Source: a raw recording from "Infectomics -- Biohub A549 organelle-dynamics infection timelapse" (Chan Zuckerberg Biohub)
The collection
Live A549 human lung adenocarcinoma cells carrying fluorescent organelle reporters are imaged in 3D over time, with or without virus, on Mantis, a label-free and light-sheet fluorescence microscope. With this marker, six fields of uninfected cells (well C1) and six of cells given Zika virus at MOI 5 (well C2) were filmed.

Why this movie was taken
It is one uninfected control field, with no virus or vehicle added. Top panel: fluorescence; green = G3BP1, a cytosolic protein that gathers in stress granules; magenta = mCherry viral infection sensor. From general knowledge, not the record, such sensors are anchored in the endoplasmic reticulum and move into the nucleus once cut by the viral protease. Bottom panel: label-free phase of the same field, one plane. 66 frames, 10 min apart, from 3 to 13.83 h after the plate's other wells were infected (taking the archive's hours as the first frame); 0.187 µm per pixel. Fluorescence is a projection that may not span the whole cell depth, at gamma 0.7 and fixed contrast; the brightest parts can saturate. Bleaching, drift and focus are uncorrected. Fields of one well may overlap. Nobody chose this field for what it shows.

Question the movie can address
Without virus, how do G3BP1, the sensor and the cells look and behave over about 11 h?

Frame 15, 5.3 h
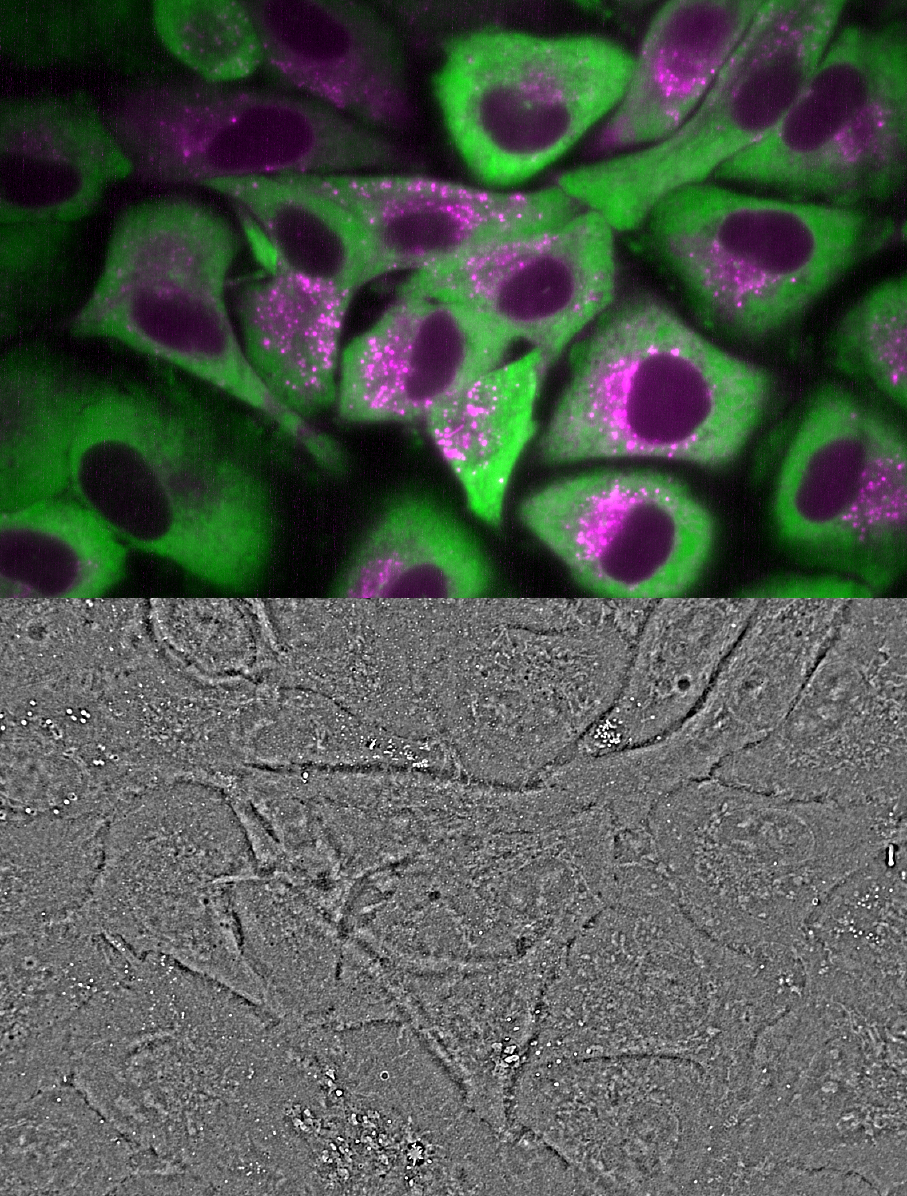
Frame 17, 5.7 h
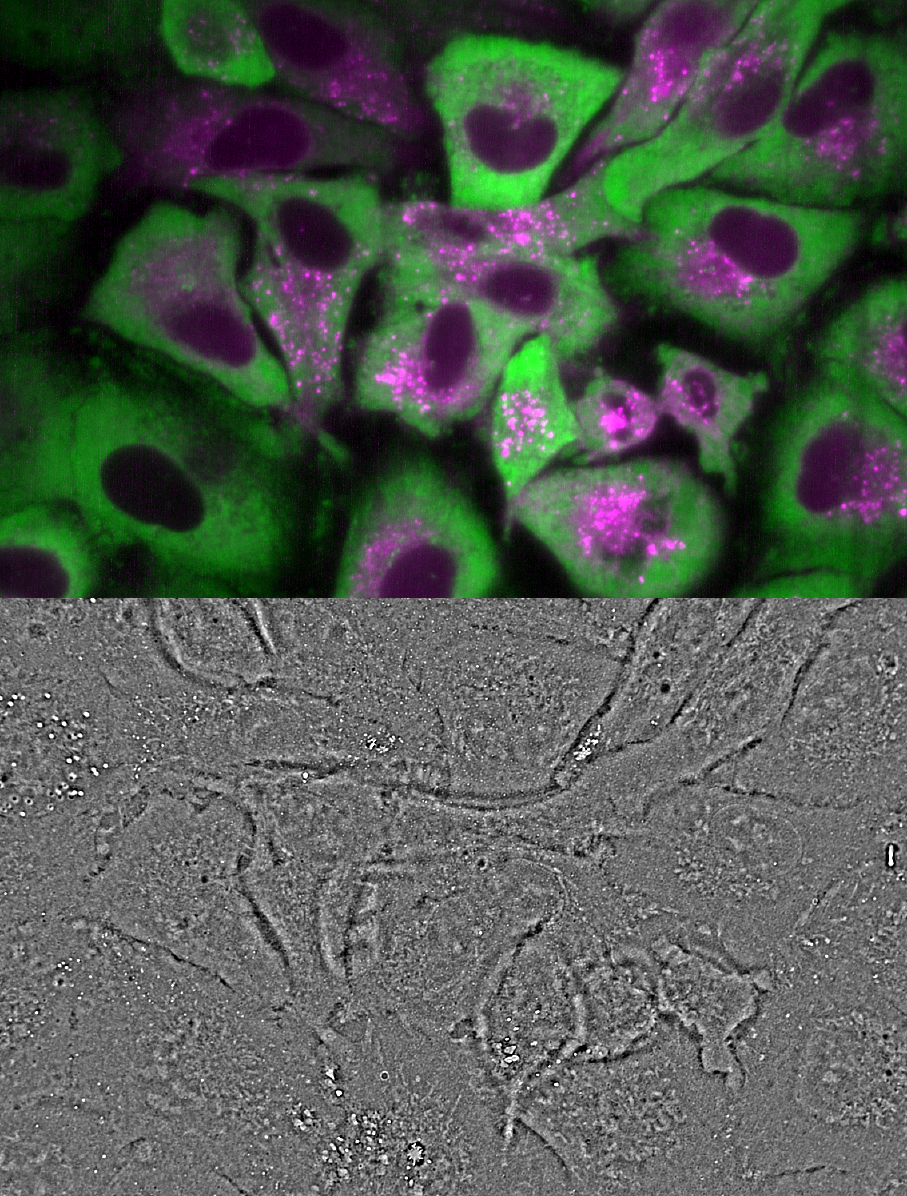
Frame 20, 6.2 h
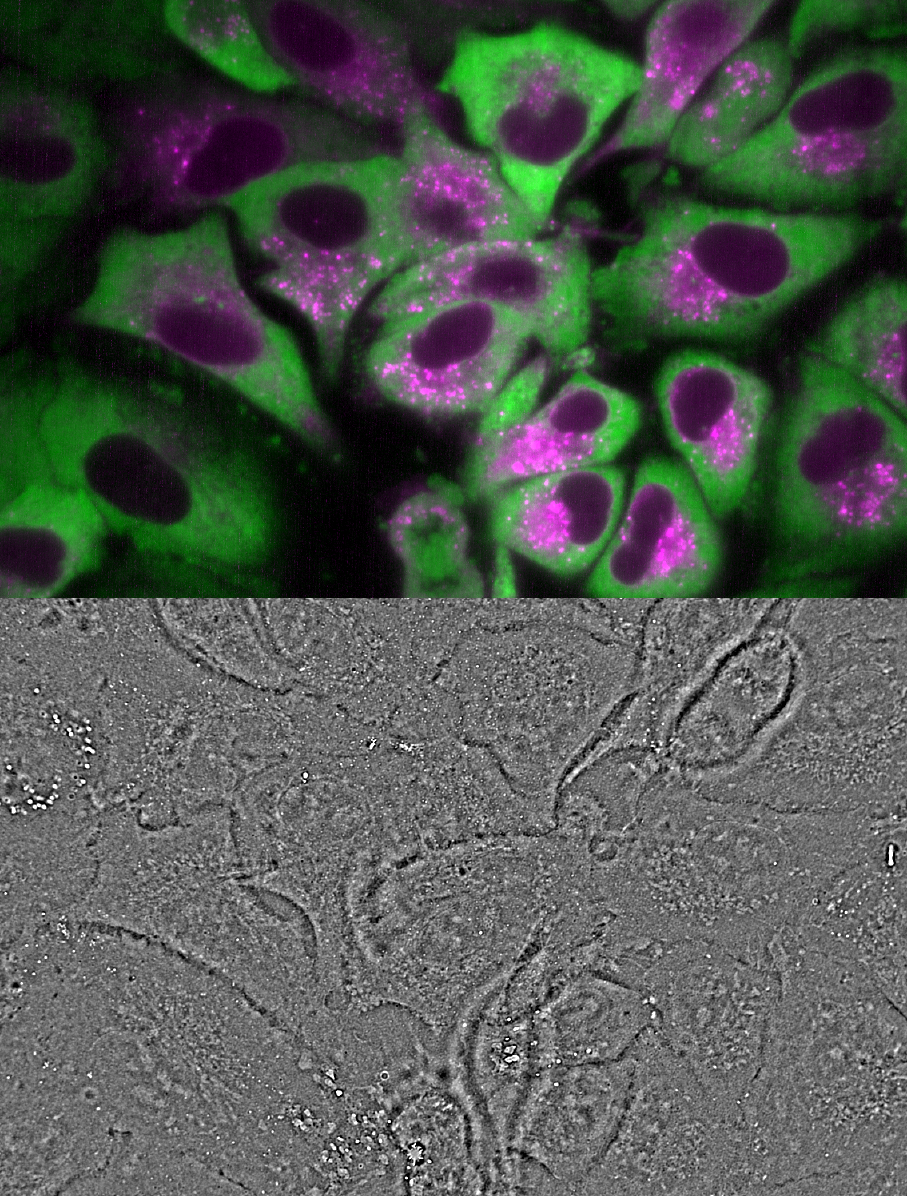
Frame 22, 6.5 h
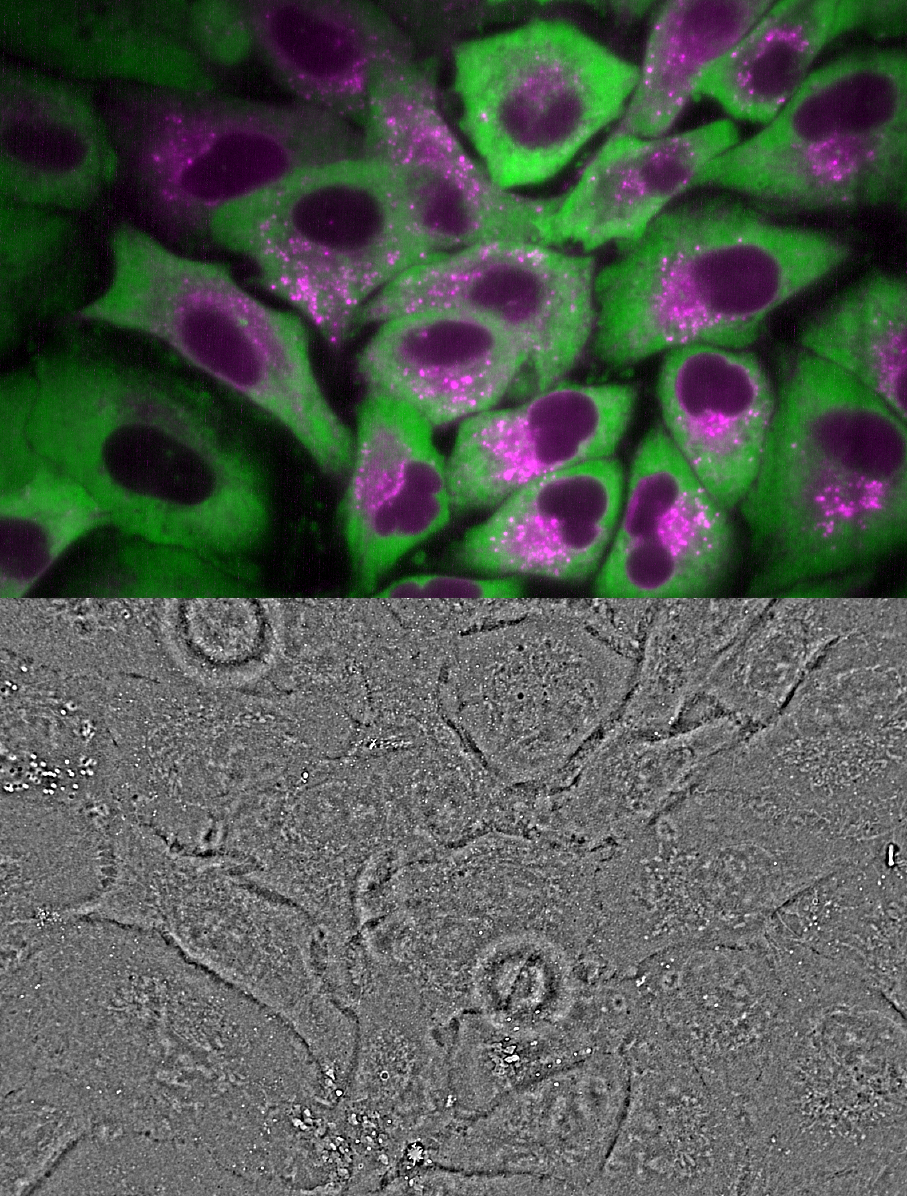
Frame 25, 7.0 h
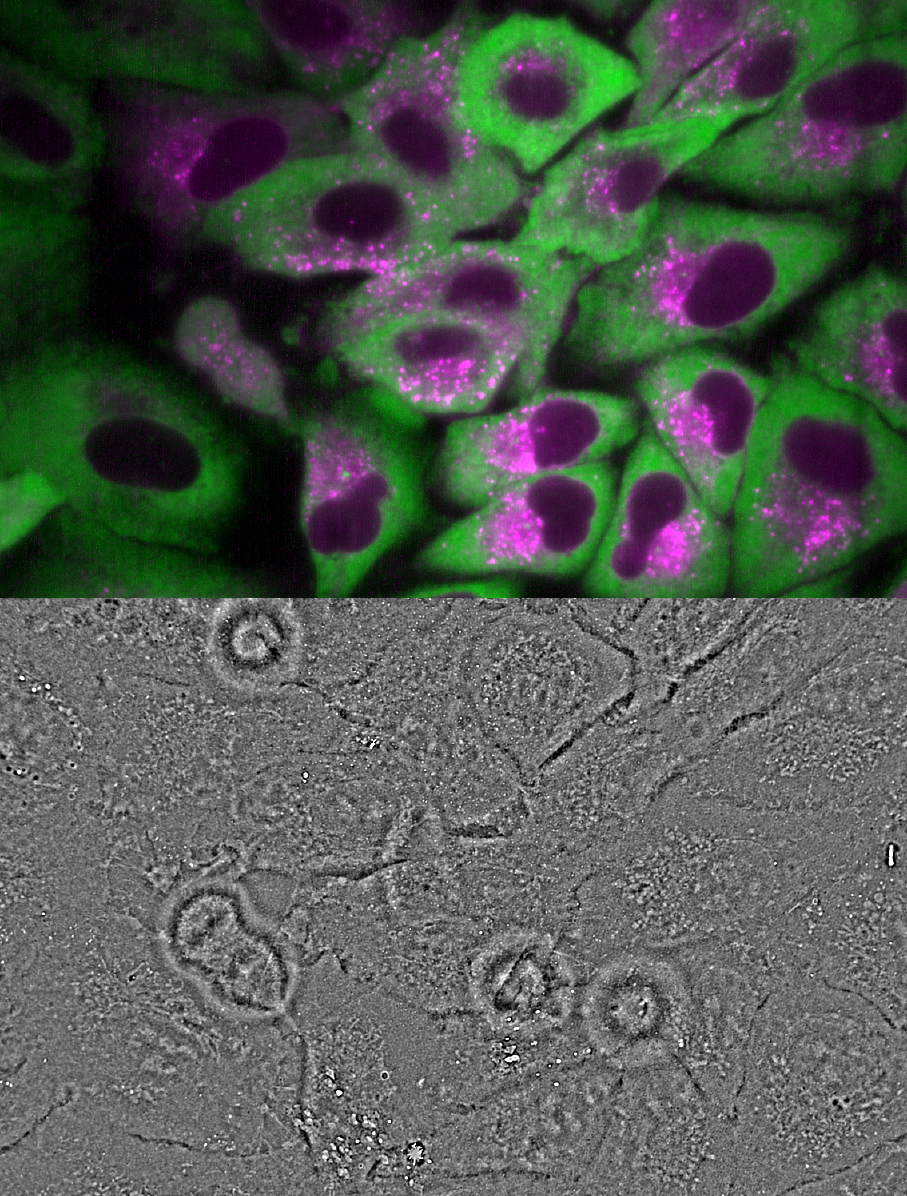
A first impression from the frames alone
Cells appear to pass from flat interphase to nucleated daughters in about 20 min, again and again. Seen: several cells are flat around a sharp nucleus in one frame and are two daughters with young nuclei two frames later (5.3 to 5.7 h; 8.5 to 8.8 h). At least a dozen cells divide in the field between 5.3 and 12.2 h. Known: human epithelial cells usually need about 40 min or more from envelope breakdown to nuclear reformation, and A549 populations usually double in about a day. Inference: either the real interval is longer than 10 min, which would also lower every speed and move the hour labels, or this patch is unusually fast and synchronised. A wrong time base would also affect any infection timeline read from this archive.

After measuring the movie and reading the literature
Cell divisions look too fast for the clock
In two films of uninfected lung cancer cells, 18 of 25 scored divisions showed only one frame without a nucleus, which is faster than human cells normally divide if frames are 10 minutes apart, so the stated spacing is probably too short.

What could not be tested comes first: there are no timestamps, no DNA label and no A549 movie at a known interval. Frame counts are measured; minutes are inferred.

G3BP1 is kept out of nuclei, so the dark hole marks an intact nucleus and its loss marks mitosis. In the main field one cell has a sharp nucleus in frame 15, is round in 16 and is two daughters in 17; its neighbour loses its nucleus in 17, is round in 18 and is two nucleated daughters in 19. The triangular cell does the same between 34 and 37. The reader's stills skipped the rounded stages, but they last one or two frames. In the main field and field 002001 I timed 25 divisions: 18 had one nucleus-free frame and 7 had two, a mean of 1.28, or 1.56 with doubtful frames added. That is 13-16 min at 10 min spacing, 26-31 at 20 and 38-47 at 30. From general knowledge human cells need about 30-50 min; I found no A549 figure, and one HEK293 study gives about 50 min to anaphase alone.

At least 27 divisions in roughly 2,840 nucleus-frames imply a 12 h doubling at 10 min, against a published 19 h. The same count fits 20 min (24 h) and is too low for 30 min (37 h). In one Zika field the sensor is in several nuclei by frames 19-22, labelled 6.0-6.5 h; a comparable A549 sensor at twice the dose first turned nuclear at 8-9.5 h (PMC5850402).

Evidence the other way: the record says 10 min, and the two infected nuclei I could follow, one of them through a gap, filled in about 2-3 h at 10 min, matching the published ramp.

Could the processing have made this? Thinned frames would produce exactly this and are part of my explanation. The projection could let dark chromosome masses pass for nuclei and shorten the count; hiding a nucleus under cytoplasm would lengthen it. Only a DNA label excludes the first.

I put 0.7 on a spacing longer than 10 min, about 20 min fitting best. Synchrony was not tested and cannot shorten each mitosis. The claim covers 25 divisions in two fields of one well. If right, speeds and hour labels of these movies change; frame order does not. Timestamps would settle it. This is a data-quality finding, not new biology.

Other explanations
1. The interval is 10 min and these cells really are without a nucleus for only about 13-16 min (0.1). For: label; both sensor ramps. Against: 18 of 25 one-frame events; 12 h doubling; HEK293-derived cells take around 50 min from breakdown to anaphase alone (PMC9343455), though that is another line.
2. The interval is 10 min and I scored too short a window (0.2). Dark chromatin plates or telophase masses exclude G3BP1 and could pass for nuclei, and early breakdown could be missed in a projection. I added 7 doubtful frames and the mean rose only to 1.56, but a DNA label is needed to exclude this.
3. Synchrony after plating raises division counts. A possible contributor under any interval; it could explain the rate, not the short duration of each event. The reader's word 'synchronised' was not tested.
4. Irregular spacing or dropped frames. Included in the 0.7 if it lengthens the spacing; no single jump stands out in a check, and short mitoses occur from frame 9 to 56.

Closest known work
Nearest opened: PMC5850402, A549 with a Zika protease sensor, live. Same cells and sensor principle; nuclear entry first at 8-9.5 h, near complete by 10-12.5 h, more than half of positive cells dead within 16 h of entry. Differs in virus strain, MOI 10 and sensor; it does not treat mitotic duration or this archive.
PMC6039982 (opened): A549 tracked every 6 min; control doubling 19 h; no control mitotic duration in the passages read.
PMC9343455 (opened): breakdown to anaphase around 50 min in HEK293-derived cells.
PMC7349056 (opened): wild-type A549 at MOI 0.1 kept confluency for 6 days; dose differs.
PMC13354794 (opened): no usable A549 number in the passages read.
Left as new: only a doubt about this plate's time label; no new biology.

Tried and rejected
Automatic nucleus counting undercounts crowded cells, and its 'bright nucleus' fraction also flags control cells, so it serves only as a rough denominator. A first tracking script gave no output. Its rerun failed on the binucleate and purple cells; of the nuclei followed, one converting cell is clean, one has a gap, and one green cell stayed below a ratio of 1. One control track ended early. Repeated or spliced fluorescence frames were not seen. Five searches for mitotic timing turned up no A549 breakdown-to-reformation time, so the normal range rests on general knowledge and one HEK293 figure. 'At least a dozen divisions' holds: 12 timed in the main movie and 2 more seen.

